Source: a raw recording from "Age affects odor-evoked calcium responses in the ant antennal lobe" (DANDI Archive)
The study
The authors image odour-evoked calcium signals in the antennal lobe of living clonal raider ants (Ooceraea biroi) and ask whether odour coding differs between nurse-like ants about two weeks old and forager-like ants about two months old. Five general odorants and two alarm pheromones were given at 3% or 48% in paraffin oil.

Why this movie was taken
It is one recording of that collection, not chosen for what it shows: a 15-day-old worker (clonal line B; ie1-DsRed, ObirOrco-QF2, 15xQUAS-GCaMP6s) given 3% 4-methyl-3-heptanol, an alarm pheromone, triggered from 2.4 to 7.4 s. GCaMP6s reports calcium in Orco-positive olfactory sensory axons in the glomeruli. Right lobe; up is lateral, right is anterior. Top row: mean of 4 planes 25-70 µm deep; bottom row: mean of 4 planes 85-130 µm deep. Left: fluorescence. Right: dF/F against the first 3 volumes (dark grey none, brighter a rise, darker a fall). 40 volumes, 1.21 s apart, 0-47.18 s; 0.385 µm per pixel. Only 8 of 33 planes are used. Planes are aligned in x and y only, so depth shifts can cause flicker or mottling; bleaching is uncorrected.

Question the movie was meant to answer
Does calcium in the glomeruli change around the odour period, and if so where, when and in which direction?

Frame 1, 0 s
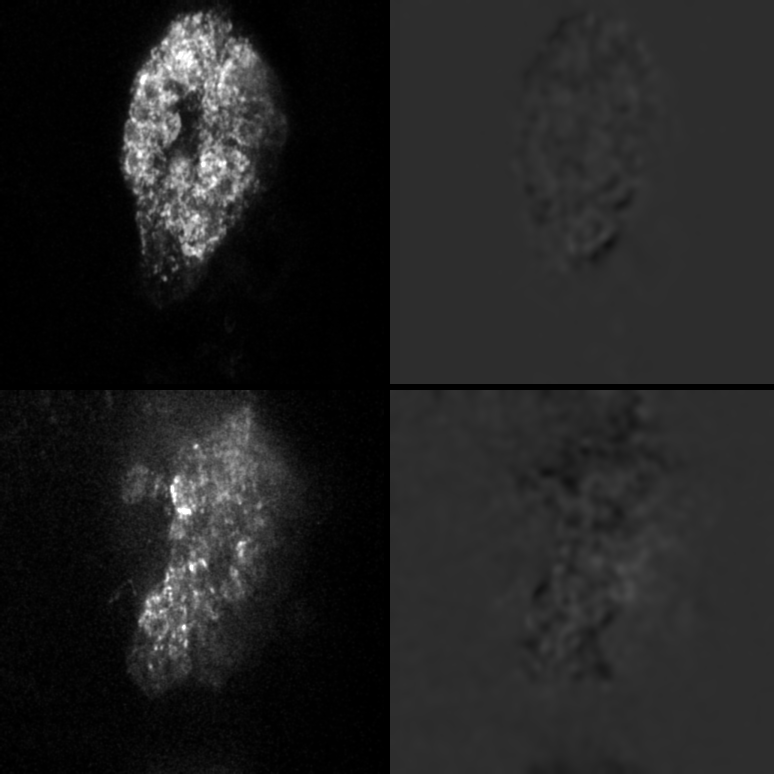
The right antennal lobe, the ant's first olfactory relay, is at rest before the odour, its sensory axon terminals holding baseline calcium. Each axon comes from a receptor neuron in the antenna. In insects generally, neurons sharing an odorant receptor converge on the same glomerulus, where they contact projection neurons and local interneurons; this ant has about 500 glomeruli. Odorant binding opens cation channels built from a tuned receptor plus Orco, spikes reach the terminals, and calcium entry there drives transmitter release. GCaMP6s reports that presynaptic calcium, with slow decay, but not the output of the lobe's other neurons.

Resting fluorescence shows the shallow glomeruli as tightly packed, rounded clusters around a dark core, probably a region with few Orco-positive terminals. Deeper, the labelled neuropil is dimmer, with a few intense spots that could be axon bundles or dense terminals.

The dF/F maps are nearly flat. Fine light and dark mottling, stronger in the deep planes with slight darkening laterally, does not follow whole glomeruli and precedes the odour, so small depth shifts or noise are likelier than signalling. The test is whether 4-methyl-3-heptanol, triggered at 2.4 s, recruits a few glomeruli or many, and whether any fall.

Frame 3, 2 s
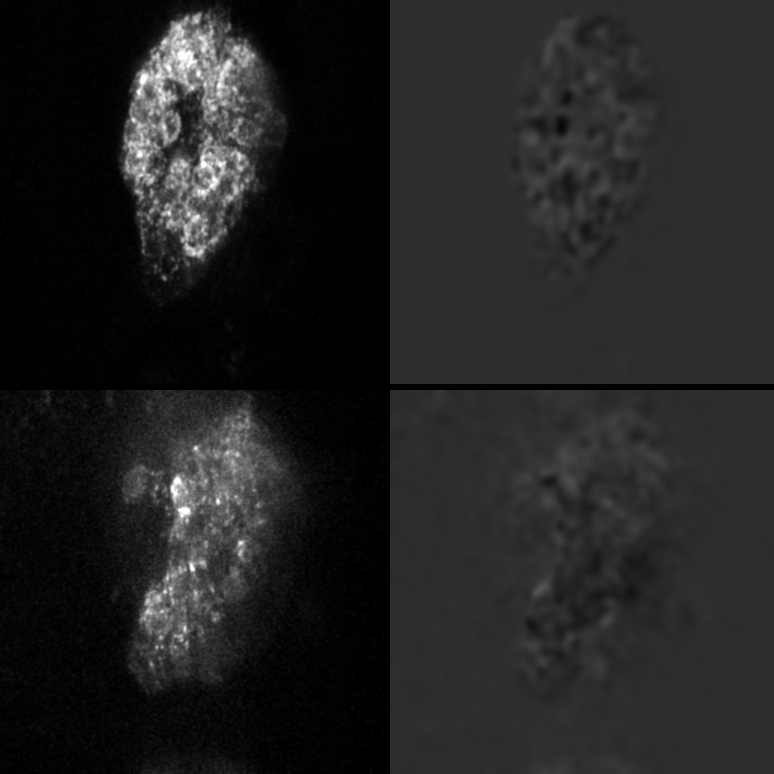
The sensory axon terminals remain at resting calcium as the odour trigger arrives; no glomerulus has yet brightened as a unit. That fits the timing: this volume falls almost at trigger onset, and the pheromone must still reach the antenna, enter the sensilla and open receptor channels before spikes can load the terminals with calcium and GCaMP6s can report it.

The mottling is somewhat coarser but has partly reversed: the deep lateral neuropil, darker at first, is now slightly lighter, while a deep anterior patch has gone from lighter to darker. Because these three volumes define the baseline, such offsetting swings are expected and are not evidence of inhibition. In the shallow lobe, several glomeruli now look more ring-like and the border of the dark core has changed, so the tissue probably shifted slightly in depth. The rings fit receptor axons ending mainly in the glomerular rim, as in honeybees. A later response should exceed this flicker and persist across volumes.

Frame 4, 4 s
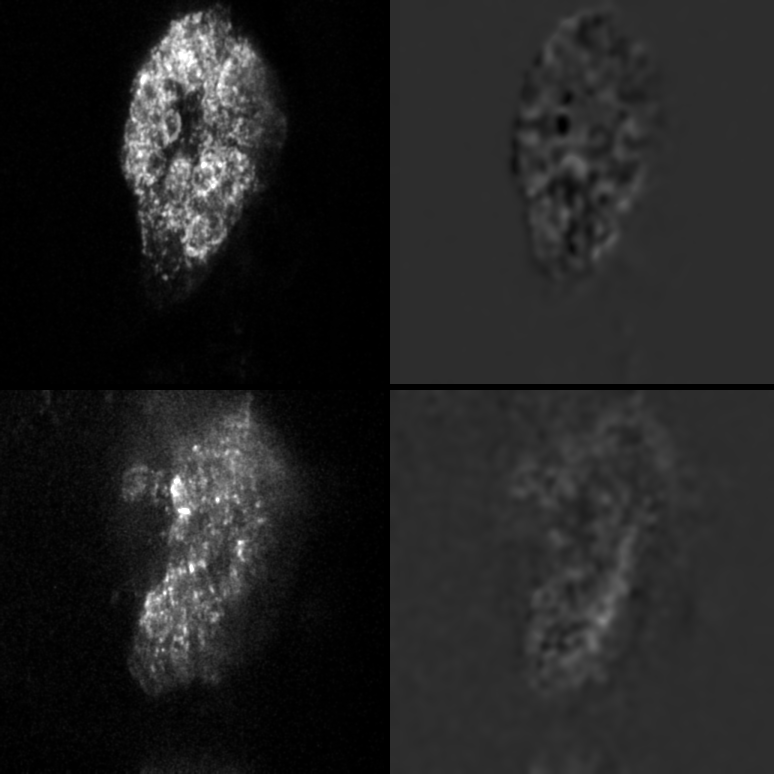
About a second after the odour trigger, the sensory terminals still show no clear glomerular response. The one coherent change is a thin strip of raised GCaMP6s signal along the anteromedial margin of the deep lobe, where the neuropil was flat or slightly darker before. Receptor axons there could be starting to load calcium, since this is early enough for the pheromone to have just arrived.

A small tissue movement explains it at least as well. The strip follows the lobe's edge rather than filling rounded glomeruli, and in the shallow lobe the anteromedial rim also lightens while the posterior rim darkens, the paired pattern a shift would leave. Stronger shallow mottling fits too, because this is the first volume outside the baseline. The dark spots are therefore not good evidence of inhibition. If calcium entry is real, the strip should grow or resolve into whole glomeruli while odour continues, given the sensor's slow decay.

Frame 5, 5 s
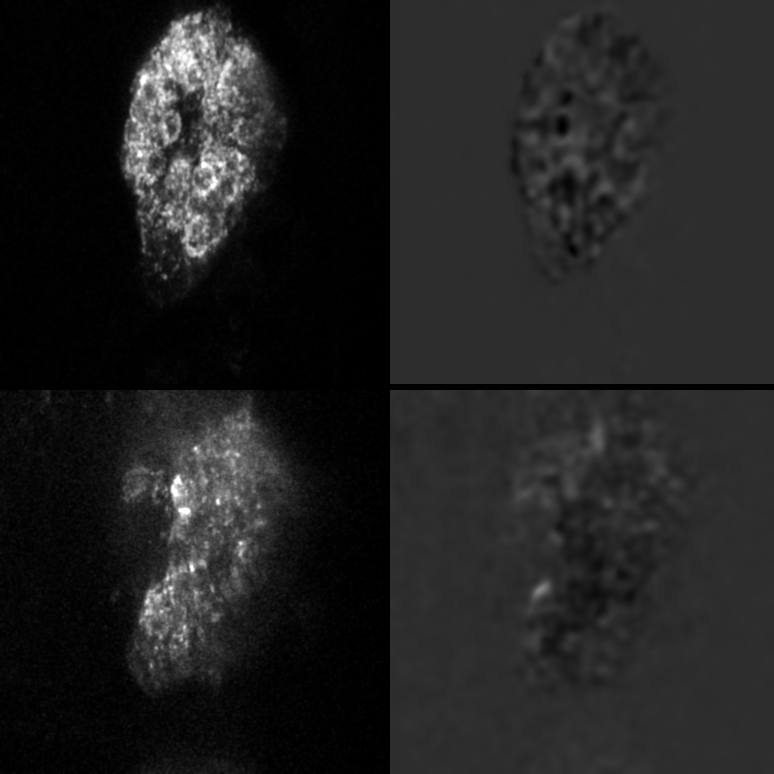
The sensory terminals still show no sustained glomerular response about 2.4 s into the odour trigger, although there has been time for pheromone-evoked spikes to arrive. The anteromedial strip has vanished and its neuropil is now slightly below baseline. GCaMP6s clears too slowly for a real calcium load to reverse within one volume while odour continues, so the strip was most likely tissue movement.

In the deep lobe, a streak on the posterior margin of the medial part is bright, and a smaller one laterally has climbed to roughly 20% above baseline from under 10% a volume earlier, while the middle has darkened. The posterior streak was already lighter at 2 s, before odour could act, and lies along a sharp, bright edge, so a slight shift explains it better than calcium entry. The lateral streak rises during the odour and is the better candidate for terminals starting to respond, if it persists. Receptor-neuron suppression or presynaptic inhibition could lower terminal calcium, yet the darkening crosses glomeruli and follows an opposite swing. The shallow dark spots persist, including one inside a ring-like glomerulus, fitting a lasting depth offset.

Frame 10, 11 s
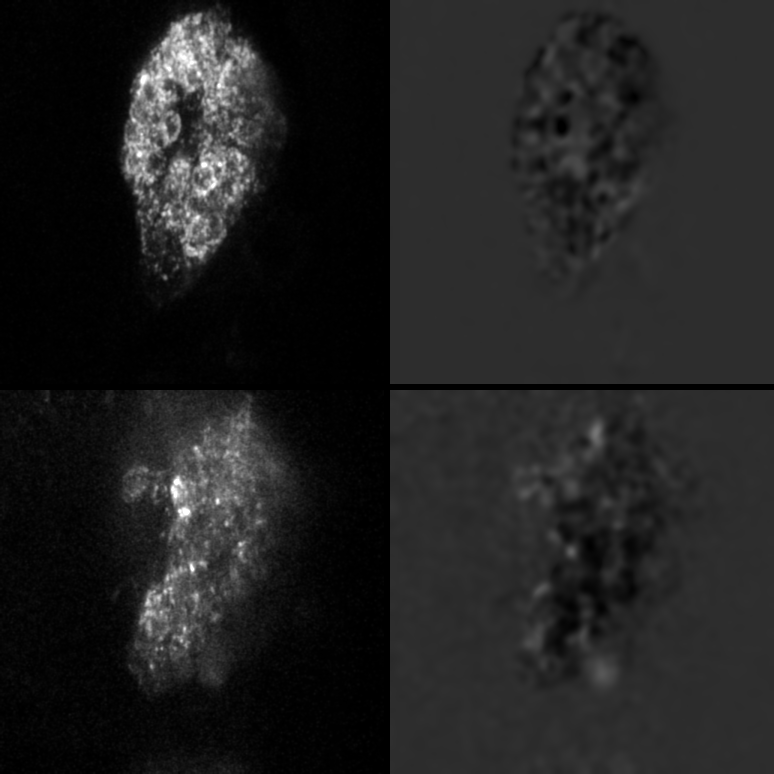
The sensory terminals of what looks like one glomerulus are now probably loading with calcium at the medial end of the deep lobe, on its anterior side. A rounded patch about 9 µm across, barely detectable near 8 s, strengthens through 10 and 11 s to about 15% and is visible in the raw GCaMP6s fluorescence, where it fills a dim, rounded structure. Such a steady, compact rise is what receptor axons sharing one odorant receptor should give, and earlier work in this species found that alarm pheromones recruit few glomeruli.

The rise begins only about when the trigger ends. Slow delivery could explain that: in a second recording of this ant with the same odour, terminals at the same place rise from about 7-8 s, and in another ant deep glomeruli also respond from about 8 s. A glomerulus drifting into the sampled depth remains possible.

The lateral streak peaked near 6 s at over 35% and has eased to just under 30%, so it rose during the odour, sooner than the patch; it could be a response or a shifted bright structure. The posterior streak has dropped to half or less, fitting an edge effect. A small spot on the posterior margin also lit up at 7 s and stays raised. The surrounding deep neuropil lightened at 7 s, then darkened broadly, crossing glomeruli, so movement plus bleaching is likelier than inhibition. A decay of the medial patch in place would favour a calcium response.

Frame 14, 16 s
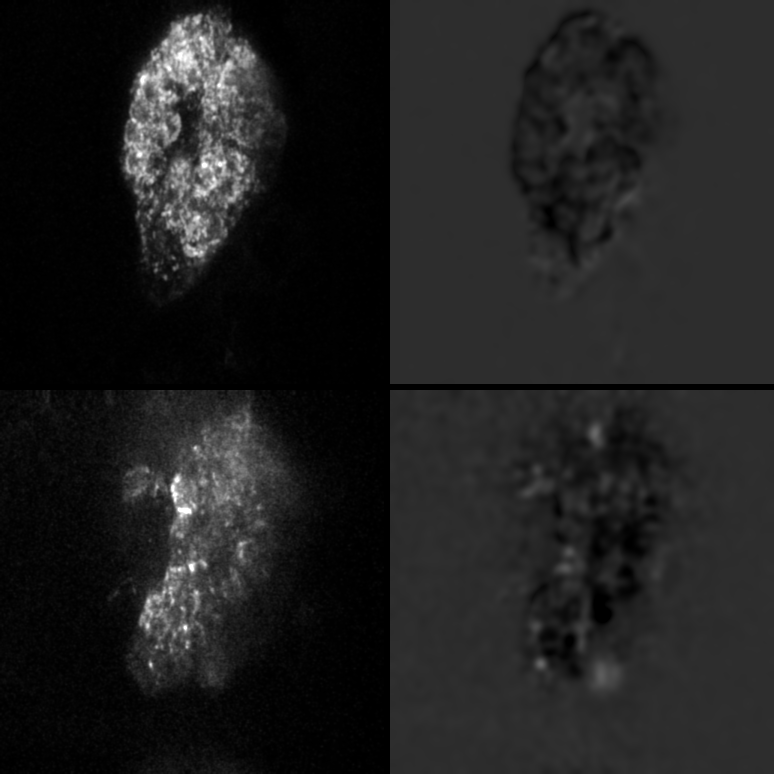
The terminals in the deep medial patch hold raised calcium through 16 s, almost 9 s after the trigger ended, at a plateau near 20% with no clear decay. The patch varies only slightly while the rest of the deep neuropil lightens around 12-13 s and then darkens sharply.

At 16 s the tissue jumps in depth: the shallow ring-like glomeruli blur, and their long-standing dark spots disappear within one volume, replaced by dark outlines. The shallow lobe now looks much as it did in the first two volumes, so it has probably returned close to its starting depth. This confirms that those spots were a depth offset rather than inhibition. An intense new dark spot beside the patch is probably also displacement, since the deep planes do not return as exactly.

The patch survives that return, which makes drift into focus an unlikely sole cause and favours calcium in these terminals. Sensor decay alone should not hold a plateau this long, so lingering pheromone or continued receptor firing probably sustains it. The lateral streak drops with the jump from nearly 30% to under 20%, so part of its brightness came from depth, but it too stays above baseline.

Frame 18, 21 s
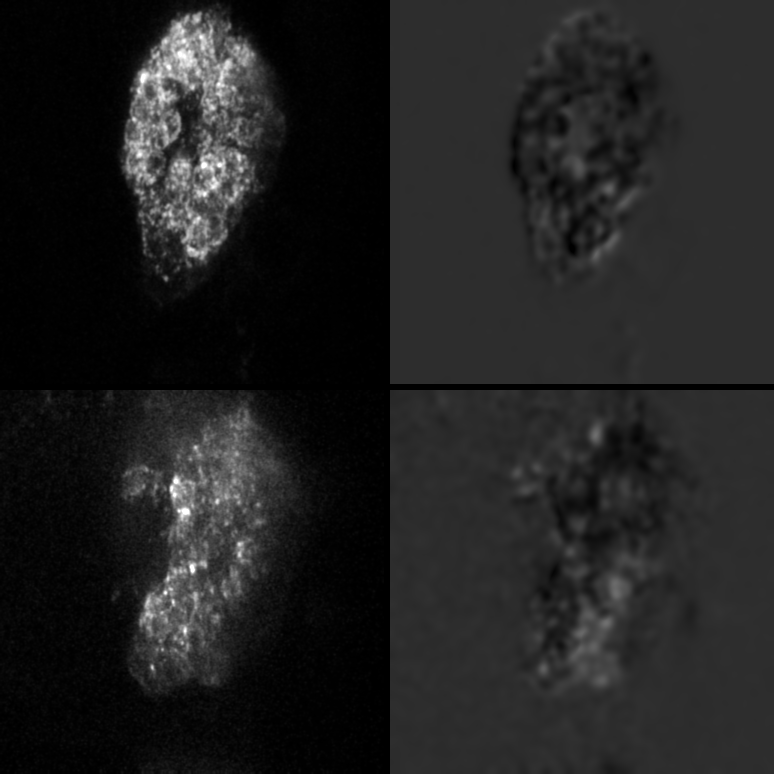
The terminals in the deep medial patch hold raised calcium, at about 16-20%, some 13 s after the trigger ended. Through 17-19 s the shallow lobe stays close to its starting depth and the patch remains bright, which supports calcium over a focus offset. GCaMP6s usually clears within a few seconds, so a response this long needs continued receptor firing, probably from lingering pheromone.

At 21 s the neighbouring deep neuropil brightens too, in a band running laterally from the patch along the anterior side. Late recruitment of more glomeruli is possible but unlikely. The intense dark spot there shrank by 19 s and is now replaced by brightening, while in the same volume the shallow glomeruli regain their ring-like look and the anteromedial rim lightens. Another tissue shift explains all of this, and argues that the dark spot was not inhibition.

The patch and the band behave differently: the band swings from well below baseline to above it, while the patch changes only by a few percent. The lateral streak holds steady at a little over 20%, well below its 6 s peak, and remains ambiguous.

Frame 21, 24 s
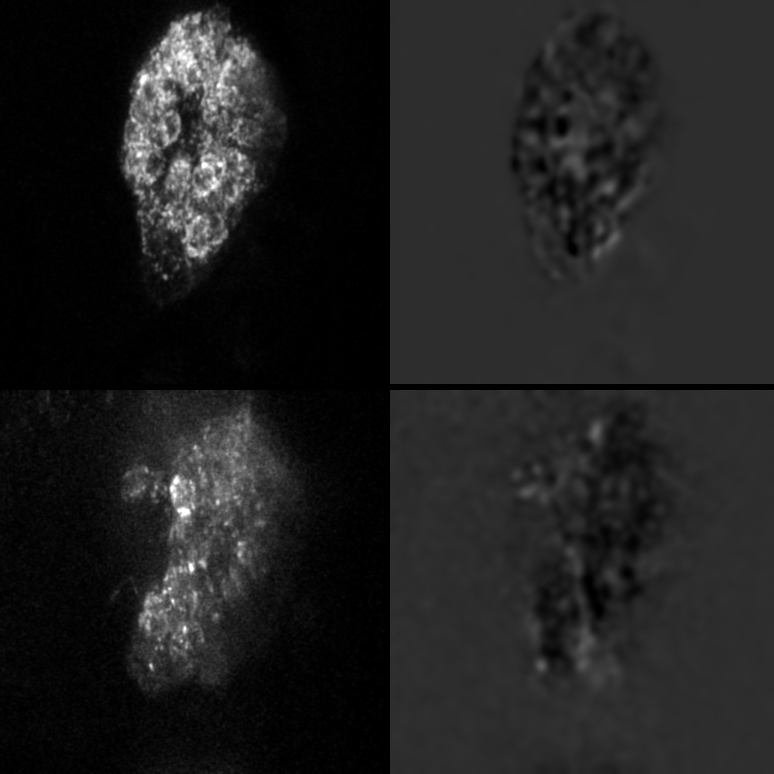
Calcium in the terminals of the deep medial patch now begins to clear, about 17 s after the odour trigger ended. The rounded patch falls from about 20% at 21 s to about 10% at 22 s and then stays there through 24 s. Receptor firing is probably waning as pheromone leaves the antenna, although the step coincides with tissue movement, which may supply part of it.

A strip just posterior and lateral to the patch behaves differently: it dims at 22 s, brightens at 23 s and dims again at 24 s together with the anterior band, whose lateral part is replaced by a dark streak. Terminals loaded by odour should not swing below baseline and back within single volumes, given GCaMP6s's slow clearance, so late recruitment and inhibition are both unlikely there. The shallow dark spots return, including the one inside a ring-like glomerulus, as the tissue moves back to the depth it held before 16 s.

The flicker therefore belongs mainly to this neighbouring strip and band rather than to the patch. The lateral streak, a little under 20%, is declining slowly.

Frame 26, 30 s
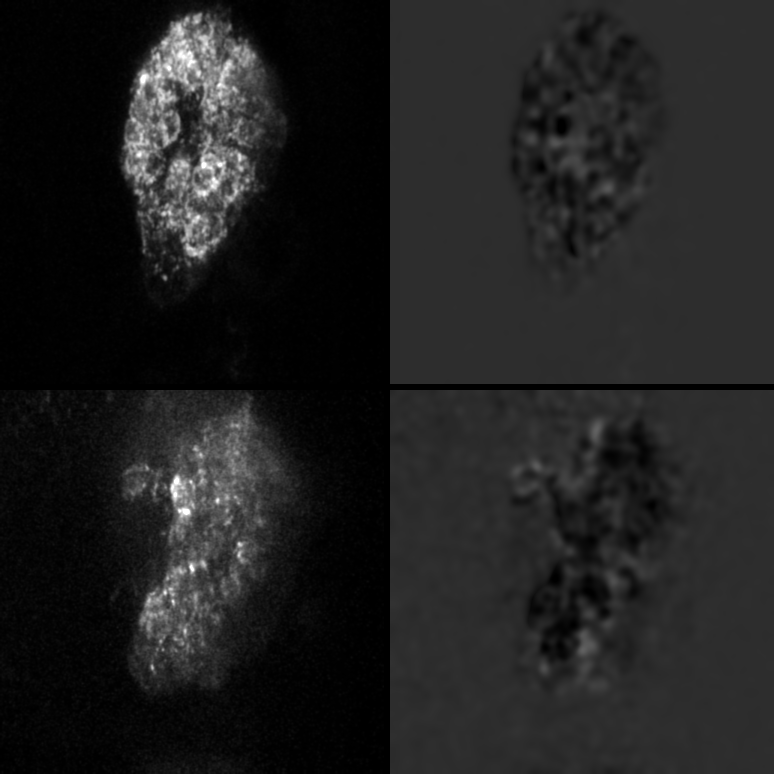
Calcium in the terminals of the deep medial patch has almost cleared by 30 s. The rounded patch stays near 10% through 28 s, then drops to about 3-5% at 29-30 s, over 20 s after the trigger ended. This is a decay in place, as receptor axons should show once their firing stops, though the last step again coincides with movement.

The strip beside it brightens strongly at 27 s, and by 28 s the brightening extends laterally as a band along the anterior side. It collapses within one volume at 29 s while much of the deep neuropil darkens, then partly returns. Renewed receptor firing could load terminals there, but GCaMP6s should not clear that abruptly, so movement is likelier.

A small, separate round cluster, probably a glomerulus posterior to the main deep neuropil, shows a brighter rim at 28 s, weaker at 29 s and back at 30 s. Its terminals line that rim, so calcium entry is possible, but a small depth shift would give the same ring. The broad darkening crosses glomeruli, again favouring movement plus bleaching over inhibition. The lateral streak holds at roughly half its 6 s peak or less, and the shallow dark spots persist as depth offsets.

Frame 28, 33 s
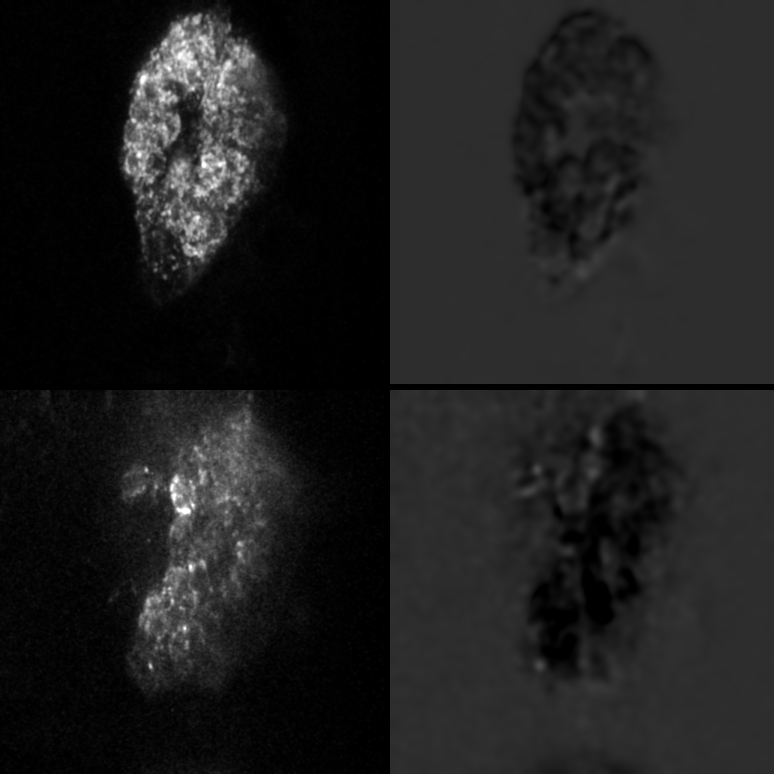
The terminals of the deep medial patch are back at resting calcium about 26 s after the trigger ended. The rounded patch is at baseline at 31 and 33 s; what remains at 31 s is the short neighbouring strip, which is barely visible by 33 s.

Tissue movement sets the rest of this step, and it offers a useful test. Between 31 and 33 s the shallow ring-like glomeruli blur and their dark spots vanish together, leaving dark outlines, while an intense dark streak deepens beside the patch. The shallow lobe is again close to its starting depth and looks much as it did at 16-19 s. At that earlier time the patch stood 16-19% above baseline; at a similar depth it is now near zero. Calcium clearing from those terminals explains this better than a change of focus. Bleaching or imperfect return of the deep planes could add to it, especially as the deep neuropil darkens more broadly, across glomeruli, which is poor evidence for inhibition.

The lateral streak has also weakened, to about 5%, so it was not a fixed offset, but it dims abruptly with this shift and stays ambiguous. The bright rim on the small posterior cluster breaks into streaks, making a depth effect likelier than calcium entry.

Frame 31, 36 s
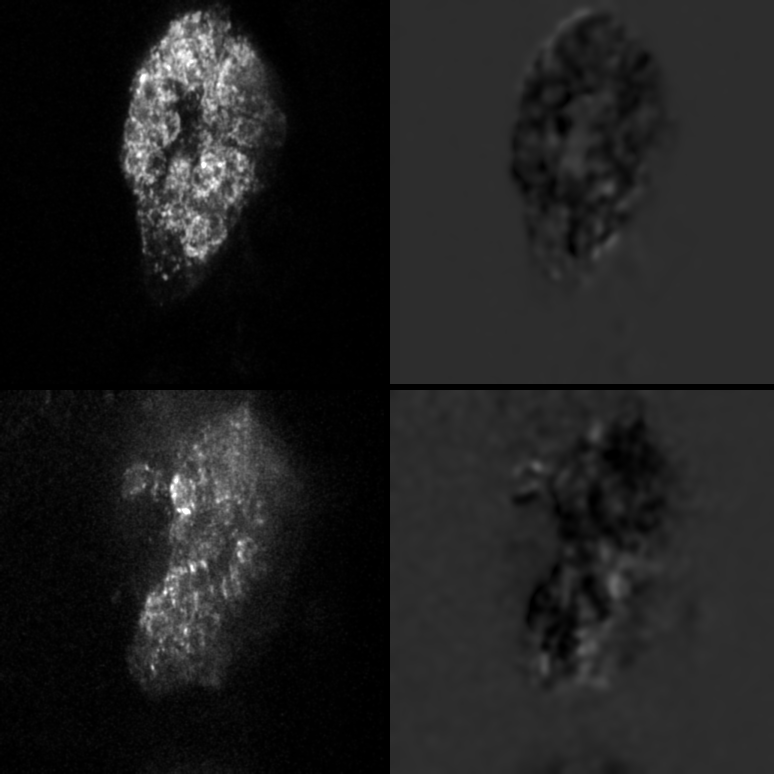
The sensory terminals show no new odour-locked response, and the medial patch's partial return at 36 s, to about 10% almost 29 s after the trigger ended, probably reflects tissue movement. Through 34-35 s the patch stays within a few percent of baseline while the shallow lobe remains near its starting depth, consistent with calcium having cleared. The dark streak beside it shrinks and re-expands. Then, within one volume, the streak mostly disappears and a patchy bright band spans the anterior side from the medial end laterally.

A late burst of receptor firing could reload these terminals, but the shallow glomeruli regain their ring-like look in the same volume, as at 21 s, and the small posterior cluster gains a dark medial edge opposite its bright lateral rim, as a displaced structure would. Movement alone can therefore lift the patch by about half its earlier peak, which limits how exactly the size of that response can be read. Remaining darkening still crosses glomeruli in both depth ranges, fitting bleaching plus movement rather than inhibition. The lateral streak is faint, at 5-10%.

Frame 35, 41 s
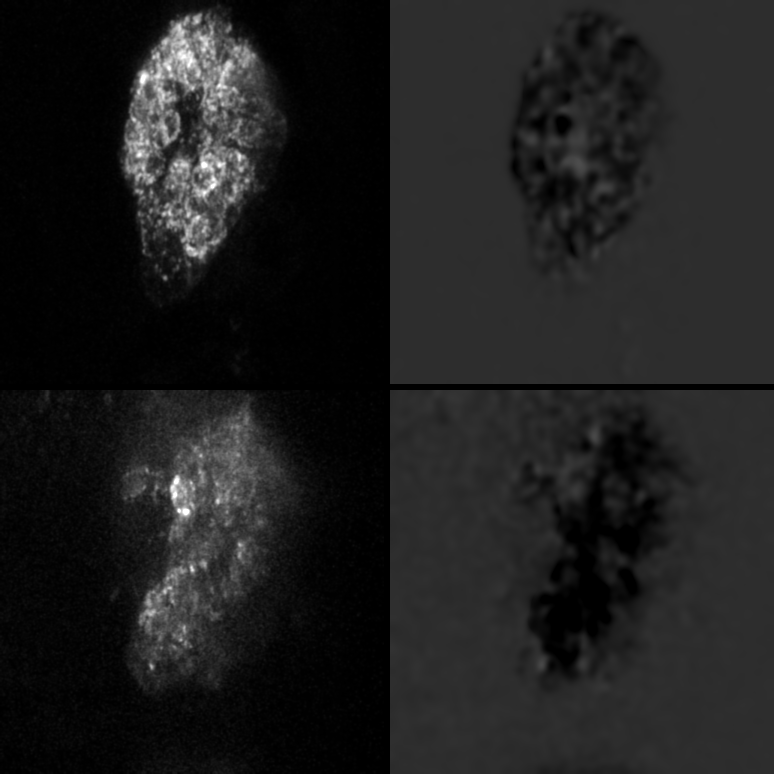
The sensory terminals show no new odour-locked response, and the deep lobe's strongest darkening so far, about 34 s after the trigger ended, is probably tissue movement. From 38 to 40 s the medial patch sinks back to baseline while the brighter part of the band farther lateral largely persists. At 41 s the band and the strip beside the patch collapse and darkening sweeps most of the deep neuropil within one volume, dimming its raw fluorescence too.

Receptor silencing or presynaptic inhibition could lower terminal calcium, but GCaMP6s should not report so large a fall that fast, and the darkening crosses glomeruli long after the odour. Bleaching is also too gradual for such a step. The shallow lobe barely darkens further and its ring-like glomeruli stay sharp with discrete dark spots, unlike at 16 and 33 s, so this is probably a different displacement, closer to the 24 s state. The small posterior cluster's paired bright and dark edges fade at 39 s, return at 40 s and vanish at 41 s, again fitting movement. The lateral streak is down to a few percent.

